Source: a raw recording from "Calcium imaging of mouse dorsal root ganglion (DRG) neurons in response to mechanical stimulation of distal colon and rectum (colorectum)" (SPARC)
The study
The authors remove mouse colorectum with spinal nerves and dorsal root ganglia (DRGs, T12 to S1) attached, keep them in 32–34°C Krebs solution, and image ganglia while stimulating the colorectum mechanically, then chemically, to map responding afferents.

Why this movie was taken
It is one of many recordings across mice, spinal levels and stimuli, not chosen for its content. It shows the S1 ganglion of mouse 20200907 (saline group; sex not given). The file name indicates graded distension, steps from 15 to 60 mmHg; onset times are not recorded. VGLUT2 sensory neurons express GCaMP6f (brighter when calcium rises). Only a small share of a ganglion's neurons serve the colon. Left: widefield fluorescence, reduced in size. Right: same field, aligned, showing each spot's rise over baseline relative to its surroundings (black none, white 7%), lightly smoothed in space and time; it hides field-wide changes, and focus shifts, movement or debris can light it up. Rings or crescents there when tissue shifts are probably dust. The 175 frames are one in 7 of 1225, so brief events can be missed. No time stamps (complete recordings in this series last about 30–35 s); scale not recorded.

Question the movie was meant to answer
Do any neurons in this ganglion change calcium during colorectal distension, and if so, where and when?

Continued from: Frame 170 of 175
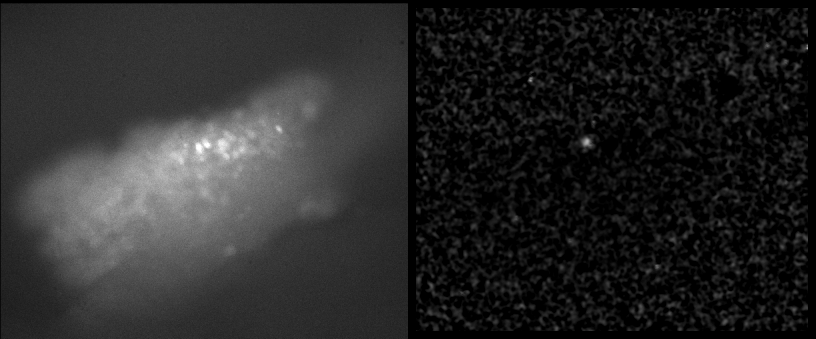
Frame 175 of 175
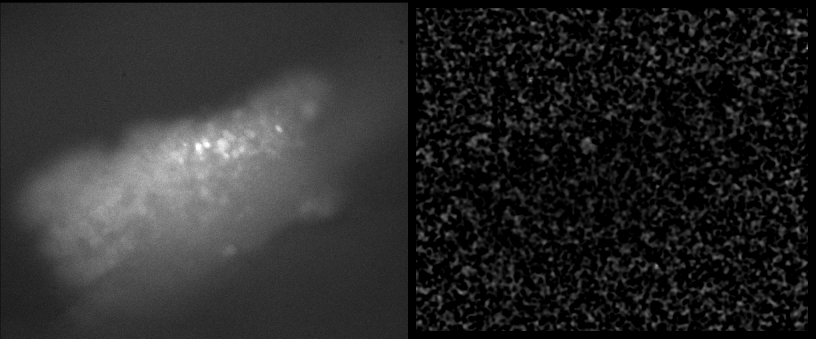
The neuron beside the bright somata probably finishes a burst and begins to clear its calcium. Its raw fluorescence peaks at about 5–6% over its surroundings three frames before the end, then dims, all within about 0.9 s if the recording has the usual length. It keeps its place and rounded shape as it dims, while the off-tissue pinpoint stays nearly steady and the tissue does not move. That fits one soma whose spikes have slowed or stopped, with pumps and internal stores removing calcium, better than moving dust.

The recovery is incomplete when the recording stops. The raw signal is still about 2% up, roughly four times its noise. The change map makes the fall look deeper because speckle rises everywhere in the last frame, even off the tissue, as it did in the first; that comes from weaker smoothing at the recording's ends, and the tip itself has not recovered.

The bright somata stay steady. The burst comes well after the last held displacement of the ganglion, with no new pull on the tissue. It is therefore a probable calcium rise in one neuron, but not one that follows the presumed distension steps.

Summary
This S1 ganglion holds pseudounipolar sensory somata, a few probably wired to the colorectum. Stretch-evoked spikes reaching a soma open voltage-gated calcium channels, brightening GCaMP6f until pumps and internal stores clear the calcium. All times assume a 30–35 s recording. The tissue was pulled aside four times, at frames 8–31, 41–64, 74–97 and 106–129, each hold lasting about 4–5 s and each going further than the last. These probably mark the four distension steps. Against this, a few single cells brightened by 2–6% and the bright somata held steady. A cell at the long margin rose late in the first hold and weakly during the second. A cell in the ganglion body fired two clear bursts in the second hold and perhaps a small one at the fourth. A cell near the end far from the tip rose between the first two holds and again in the third. The strongest rise, beside the bright somata, began 6–7 s after the fourth hold and had only partly recovered when recording ended. The tip signal tended to rise with the pulls and fall with the releases, so it reports position or focus rather than firing.

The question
Yes, some neurons probably change calcium, but this recording alone does not show a distension response. The firmest are the cell beside the bright somata (frames 166–175) and the body cell (52–58 and 61–65). The margin cell (30–32, weakly 42–49 and 62–63) and the far-end cell (36–41, 84–87) are weaker. None rises at every presumed step or more strongly at higher ones. In a second recording of this ganglion, labelled as another layer, a cell at the margin position fires repeatedly during all four holds and is quiet before the first and after the last. The margin cell is therefore the best candidate for a colon afferent, perhaps out of focus here. In that recording the cell beside the bright somata fires once, around the end of the first hold, so its timing does not follow the steps. Pressure was not logged, small changes beside sharp features follow the pulls themselves, and deep cells or events between sampled frames could be missed. Few responders are expected: in related work only 8.3% of 791 colorectal afferents lay in S1, against 90.8% in L6 (PMC6513768).

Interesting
1. The margin cell seems to be active during the holds, clearly in the second recording and weakly here. Low-threshold stretch-sensitive endings could do this; so could rhythmic gut contractions during filling. I am fairly confident that it is a neuron, and moderately that distension drives it. Logging pressure, repeating the steps with the cell in focus and cutting the pelvic nerve would test it.

2. The strongest rise comes when the gut is presumably relaxed. It could be spontaneous firing, an after-effect of the strongest step, or an afferent from another organ. I am confident that it is calcium and doubt a direct link to pressure. Long recordings without distension and retrograde tracing from the colon would separate these.

3. The brightest somata keep their level throughout. They may express more sensor, lie nearer the surface or hold high resting calcium after dissection. Their steadiness is well supported; its cause is unknown. Depolarising them with potassium and staining for dead cells would tell.

